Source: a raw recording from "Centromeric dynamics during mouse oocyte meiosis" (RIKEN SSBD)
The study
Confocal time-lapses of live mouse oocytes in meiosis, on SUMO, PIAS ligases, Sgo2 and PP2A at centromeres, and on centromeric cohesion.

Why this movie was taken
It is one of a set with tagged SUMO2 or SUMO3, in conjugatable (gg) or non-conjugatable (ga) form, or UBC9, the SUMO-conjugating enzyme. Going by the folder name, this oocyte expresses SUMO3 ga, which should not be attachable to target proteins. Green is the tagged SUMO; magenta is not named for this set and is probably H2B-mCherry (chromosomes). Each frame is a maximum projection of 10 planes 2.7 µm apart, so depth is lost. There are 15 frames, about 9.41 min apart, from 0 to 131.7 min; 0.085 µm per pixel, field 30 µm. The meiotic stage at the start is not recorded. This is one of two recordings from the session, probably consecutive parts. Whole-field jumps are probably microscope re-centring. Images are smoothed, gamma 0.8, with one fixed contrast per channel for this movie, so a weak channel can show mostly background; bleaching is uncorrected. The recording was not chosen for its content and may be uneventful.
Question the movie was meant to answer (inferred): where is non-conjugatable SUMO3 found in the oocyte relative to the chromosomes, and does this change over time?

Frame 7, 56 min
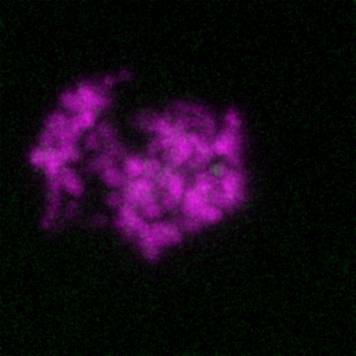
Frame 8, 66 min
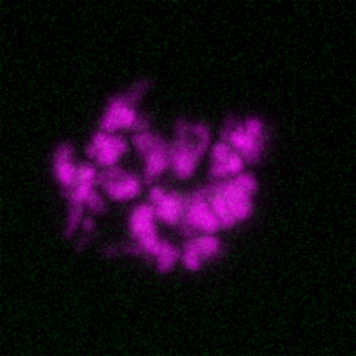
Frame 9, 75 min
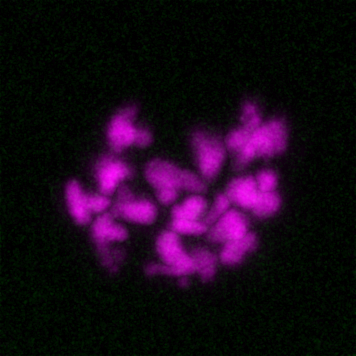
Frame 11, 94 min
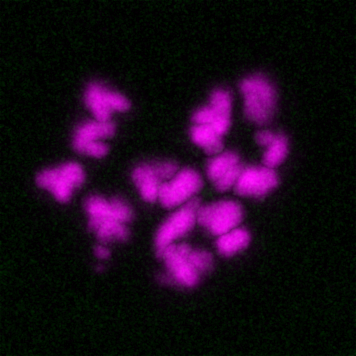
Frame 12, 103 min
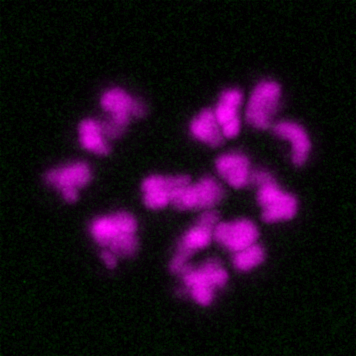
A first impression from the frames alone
A chromatin-held fraction of non-conjugatable SUMO3 is released over more than 80 min after the free pool has gone. Frames, with ratios from the notes: the diffuse nuclear pool is gone by 47 min, yet chromatin remains about 4.5 times its surroundings, then 3, 2, 1.5 and 1.2 times by 132 min, while H2B stays bright. Established knowledge: free small proteins mix through cytoplasm much faster than this. Inference: the ga protein has a slowly exchanging chromatin-bound state, non-covalent or from residual conjugation, that fades as chromosomes condense. Bleaching should affect bound and free signal alike, so it does not easily explain a falling ratio, although background offset could distort the ratio.

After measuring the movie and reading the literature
SUMO3-ga leaves chromatin within ~30 minutes of nuclear breakdown
In both of two mouse eggs filmed through breakdown of the nucleus, a tagged SUMO3 that should not attach to other proteins lingered on the condensing chromosomes and in small spots, then roughly halved in each of the next two 9-minute intervals, so most of it was gone in about half an hour rather than being released over more than 80 minutes.

The needed mechanistic tests cannot be run on these data: no tag-only oocyte, no conjugatable SUMO3 filmed through breakdown, no photobleaching or blot. What follows is therefore a localisation and a time course in two oocytes, not a binding mechanism.

The large green disc of the first frames is the oocyte nucleus with a chromatin-ringed nucleolus. It leaks at 38 min, and by 47 min the free SUMO3-ga pool is gone. Green remains on condensing chromatin at 23.6 units, against 4.5 just outside and 6.2 in the gaps, and rises with H2B density. The second oocyte, L5, does the same: 2 of 2.

The reader's duration was wrong. The ratio to surroundings falls slowly because the surroundings are already at background. With background subtracted, 51% of the first excess remains after one interval, 23% after two, 14% after three. Tau is 11.9 min, and 9.1 min in L5, whose decay starts one frame earlier with its own breakdown. Seven measurement variants give 8.2-13.5 min. But each fit rests on about three informative frames, and a slower, faint tail follows. 

That tail is above shifted masks to the end in both oocytes, and in the continuation of the main oocyte lasts to about 212 min. Similar fading excesses occur in the UBC9 movie and one of two conjugatable SUMO3 movies, so it is not evidence for a ga-specific slow state. Neither is it fully explained.

Bleed-through cannot give a green signal that falls while H2B brightens. Bleaching could lower the ratio, contrary to the reader, but 49-60% is lost per exposure here against 2-9% on chromosomes in the four later movies. Laser settings are unknown, and import may hide bleaching before breakdown.

Binding to chromatin is only part of it: the brightest spots lie where H2B is low, probably nuclear-body remnants. They do not drive the curve. SIM binding, residual conjugation and passive slow escape all remain open.

Could the processing produce this? Maximum projection can stack spots over chromatin and hides depth; display clipping (about 20% zero pixels) distorts the faint tail and the raw ratio. Neither readily makes a several-fold local excess that halves at each oocyte's own breakdown. Medians and area-integrated values agree, but single planes were unavailable.

The closest opened paper, PMC11496499, reports endogenous SUMO-2/3 on chromatin after breakdown. New here is only the half-hour loss of the ga form. The source paper was not found.

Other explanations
1. Residual conjugation of ga, with deconjugation or eviction of targets: about 25%; cannot be tested. 2. Passive slow escape from nuclear remnants/compacting chromatin, or behaviour of the tag: about 30%; off-chromatin spots favour it, correlation with H2B density weighs against it. 3. Bleaching: about 5%. The reader's argument is wrong, since the surroundings are at background floor and bleaching of a static pool would lower the ratio. Against bleaching: loss is 49-60% per exposure just after breakdown, but 2-9% per frame for the chromosome excess in the four later movies (laser settings may differ), and nuclear contrast was flat before breakdown in main (31.5, 30.8, 33.0, 33.6) and L5 (27.0, 26.5, 26.0). Caveats: nuclear import could hide bleaching before breakdown, and that contrast already halved in the last frame before the free pool vanished (main 16.5 at 38 min, L5 13.8 at 28 min). 4. H2B bleed-through: excluded for the early signal (green falls 24 to 5 as H2B rises 94 to 175); possible in the last 1 unit. 5. Non-specific tail: about 70% for the part after about 85 min. UBC9 excess ratio 1.24 fading to about 1.0, gg L17 1.60 to about 1.1-0.9; but gg L13 has almost none (1.06-1.22), so the tail is not universal. 6. Focus or re-centring: unlikely, H2B stays sharp and brightens.

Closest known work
Nearest: PMC11496499 (opened, passages read): endogenous SUMO-2/3 in fixed mouse oocytes is mainly nuclear at GV, aggregates on chromatin after GVBD and is on chromosomes in pre-MI/MI. Same place and stage; differs in being conjugatable, fixed, persistent and without kinetics. PMC9194678 (opened, passages read): SUMO in nucleolus and peri-centromeric heterochromatin of maturing oocytes, then around chromosomes with PML; no ga form, no release. PMC4616058 (opened, passages read): SENP3 around chromosomes after GVBD, knockdown lowers SUMO-2/3 conjugates; no ga form. PMC10172491 (opened, passages read): review, nothing matching in the passages. PMC11806350 (not opened, abstract only): PICH uses SIMs to bind SUMOylated chromosomal proteins in mitosis. Left as new: only the roughly half-hour loss of a ga form from chromatin, in two oocytes.

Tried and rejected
Raw ratio as a release curve: rejected, denominator is at background floor. H2B bleed-through for the early signal: rejected, channels move in opposite directions. Chance overlap: rejected by shifted masks in both oocytes. Dependence on mask, bright bodies, statistic or area: tau 8.2-13.5 min throughout. Starting the fit one frame later: tau 10.5 and 9.0, residual 13-15% of the new start. Continuation: the last main frame matches the first of SUMO3ga_1_L11 (shifted H2B correlation 0.75 vs 0.37-0.39 for others); there a weak excess (ratio 1.26 to 1.12) lasts to about 212 min, is gone at 265, but comparable fading excess occurs in UBC9 and gg L17. Missing: tag-only, gg through breakdown, FRAP, blots, single planes. Brightness between movies was not compared because contrast differs.

